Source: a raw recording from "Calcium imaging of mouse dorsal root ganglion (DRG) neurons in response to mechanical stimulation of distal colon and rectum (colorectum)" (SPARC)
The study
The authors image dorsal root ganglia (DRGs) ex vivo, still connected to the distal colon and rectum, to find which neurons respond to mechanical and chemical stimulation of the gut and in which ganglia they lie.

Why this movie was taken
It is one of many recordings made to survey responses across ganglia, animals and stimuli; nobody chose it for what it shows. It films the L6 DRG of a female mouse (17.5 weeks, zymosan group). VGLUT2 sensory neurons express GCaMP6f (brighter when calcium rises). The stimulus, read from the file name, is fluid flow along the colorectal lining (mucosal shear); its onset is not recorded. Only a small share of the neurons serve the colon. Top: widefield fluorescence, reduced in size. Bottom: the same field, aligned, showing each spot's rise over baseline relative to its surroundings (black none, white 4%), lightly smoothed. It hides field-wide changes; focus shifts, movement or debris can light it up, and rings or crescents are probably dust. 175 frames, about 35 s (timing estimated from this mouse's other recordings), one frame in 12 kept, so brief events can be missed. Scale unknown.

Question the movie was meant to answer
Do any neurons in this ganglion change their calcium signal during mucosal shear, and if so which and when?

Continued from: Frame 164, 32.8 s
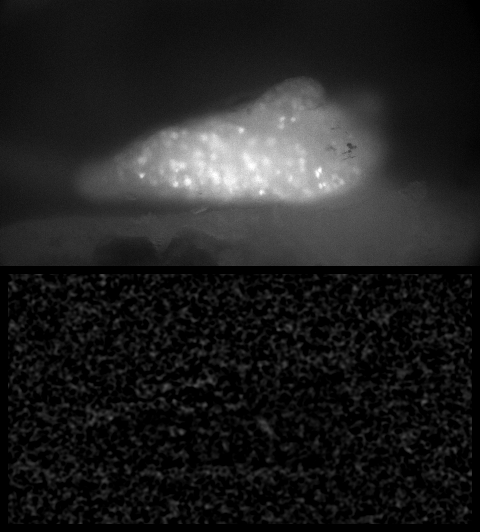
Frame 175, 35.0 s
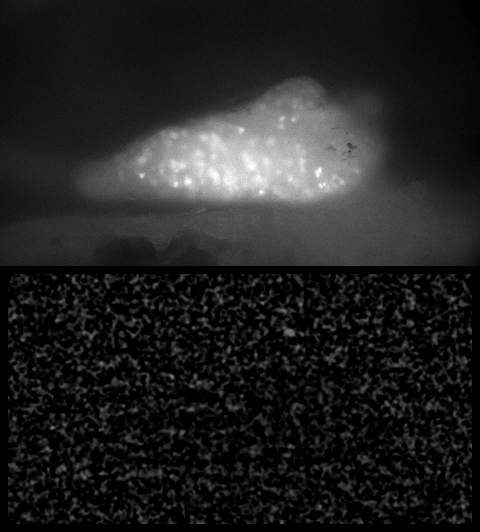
Most neurons stay quiet to the end, although a central spot holds steady for a while. The faint streak of 32.8 s becomes a compact spot by 33.2 s and keeps nearly the same place through 34.8 s, at little more than 1%. Low-rate firing in one neuron could hold calcium up this way, with each spike's entry offsetting removal. The spot lies where patches also appeared at 0.4–1.8 s and at several later times, so this is not a new response.

Faint lines along the ganglion's borders accompany it, but they have marked the ganglion's resting position since 28.2 s and cannot explain why the spot comes and goes. By 35.0 s it is lost, while a signal stands out just beyond the upper lobe, where no somata lie. The speckle is stronger in this last frame, so a weak remaining rise could be hidden.

No soma shows a clear rise in the raw fluorescence, and the ganglion as a whole has only dimmed by about 1% since the start. The movie therefore shows no convincing response to shear, but weak or brief changes, and neurons outside this focal plane, could be missed.

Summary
The L6 ganglion houses sensory neurons that carry signals from the periphery to the spinal cord. Flow along the colorectal lining should deform the endings of the few that serve the gut. If the resulting spikes invade the soma, calcium enters and GCaMP6f brightens, then dims as calcium is cleared.

From 0 to 35 s the neurons held steady fluorescence, and none rose by 3%. The whole preparation lay still until 5.2 s, jumped at 6.2–6.4 s, trembled, and jumped the other way at 28.0–28.2 s. The recording was already aligned, which hides most of this. The timing probably marks flow starting and stopping. No soma brightened clearly at either jump. A weak central patch, 1–2%, came and went throughout. It alternated between two neighbouring positions, each dark while the other was bright, in step with a crescent just beyond the upper lobe, where no somata lie. This happened equally while the tissue was still, so it is neither a shear response nor ganglion movement. Both signals recur at the same places on the ganglion in its other recordings, even when it lies elsewhere in the field, so fixed dust is unlikely too.

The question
Partly. Within this focal plane no neuron showed a convincing calcium response, so I cannot name a responder. Shear probably ran from about 6 to 28 s. Other recordings support that: the field jumps near 6 s in both other shear recordings of this ganglion and again near 28.6 s in one, and during distension it shifts in steps of roughly 5 s, as published pressure steps do (PMC6513768). In each of those two shear recordings a compact soma rises by more than 3%, so such a signal would have been seen here. One was already active before the jump, so not every active soma is driven by shear. The largest central rise here was 2%, at 30.6 s, after flow had probably stopped. The movie cannot show that L6 is insensitive to shear: few neurons serve the colon, and deep, brief or weak changes could be missed. A large ganglion-wide rise is unlikely, because mean fluorescence only fell by about 1%.

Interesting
1. Flow seems to push on the ganglion mechanically. The jumps at about 6 and 28 s fit load starting and ending in the attached gut. Gut contractions are less likely if the bath held nifedipine, as in published work with this preparation (PMC6513768). I am confident of the movement and moderately confident of its source. Logging the pump and repeating with the nerve slack would test it.

2. Something may sway over the ganglion, perhaps a loose strand of tissue in the bath, giving the paired patch and crescent. My confidence is moderate that it is not calcium and low about its identity. Stopping bath perfusion, cleaning the surface, or imaging a calcium-insensitive label would decide. Blocking spikes with tetrodotoxin and lidocaine should leave it unchanged.

3. Dark, partly branched marks lie over one end of the ganglion in every frame and in this ganglion's other recordings, so they belong to the tissue. They could be pigment cells in its covering, as occur in the brain meninges of pigmented mice (PMC4658736), or attached debris. My confidence is low. Brightfield imaging and staining for a melanocyte marker would decide.

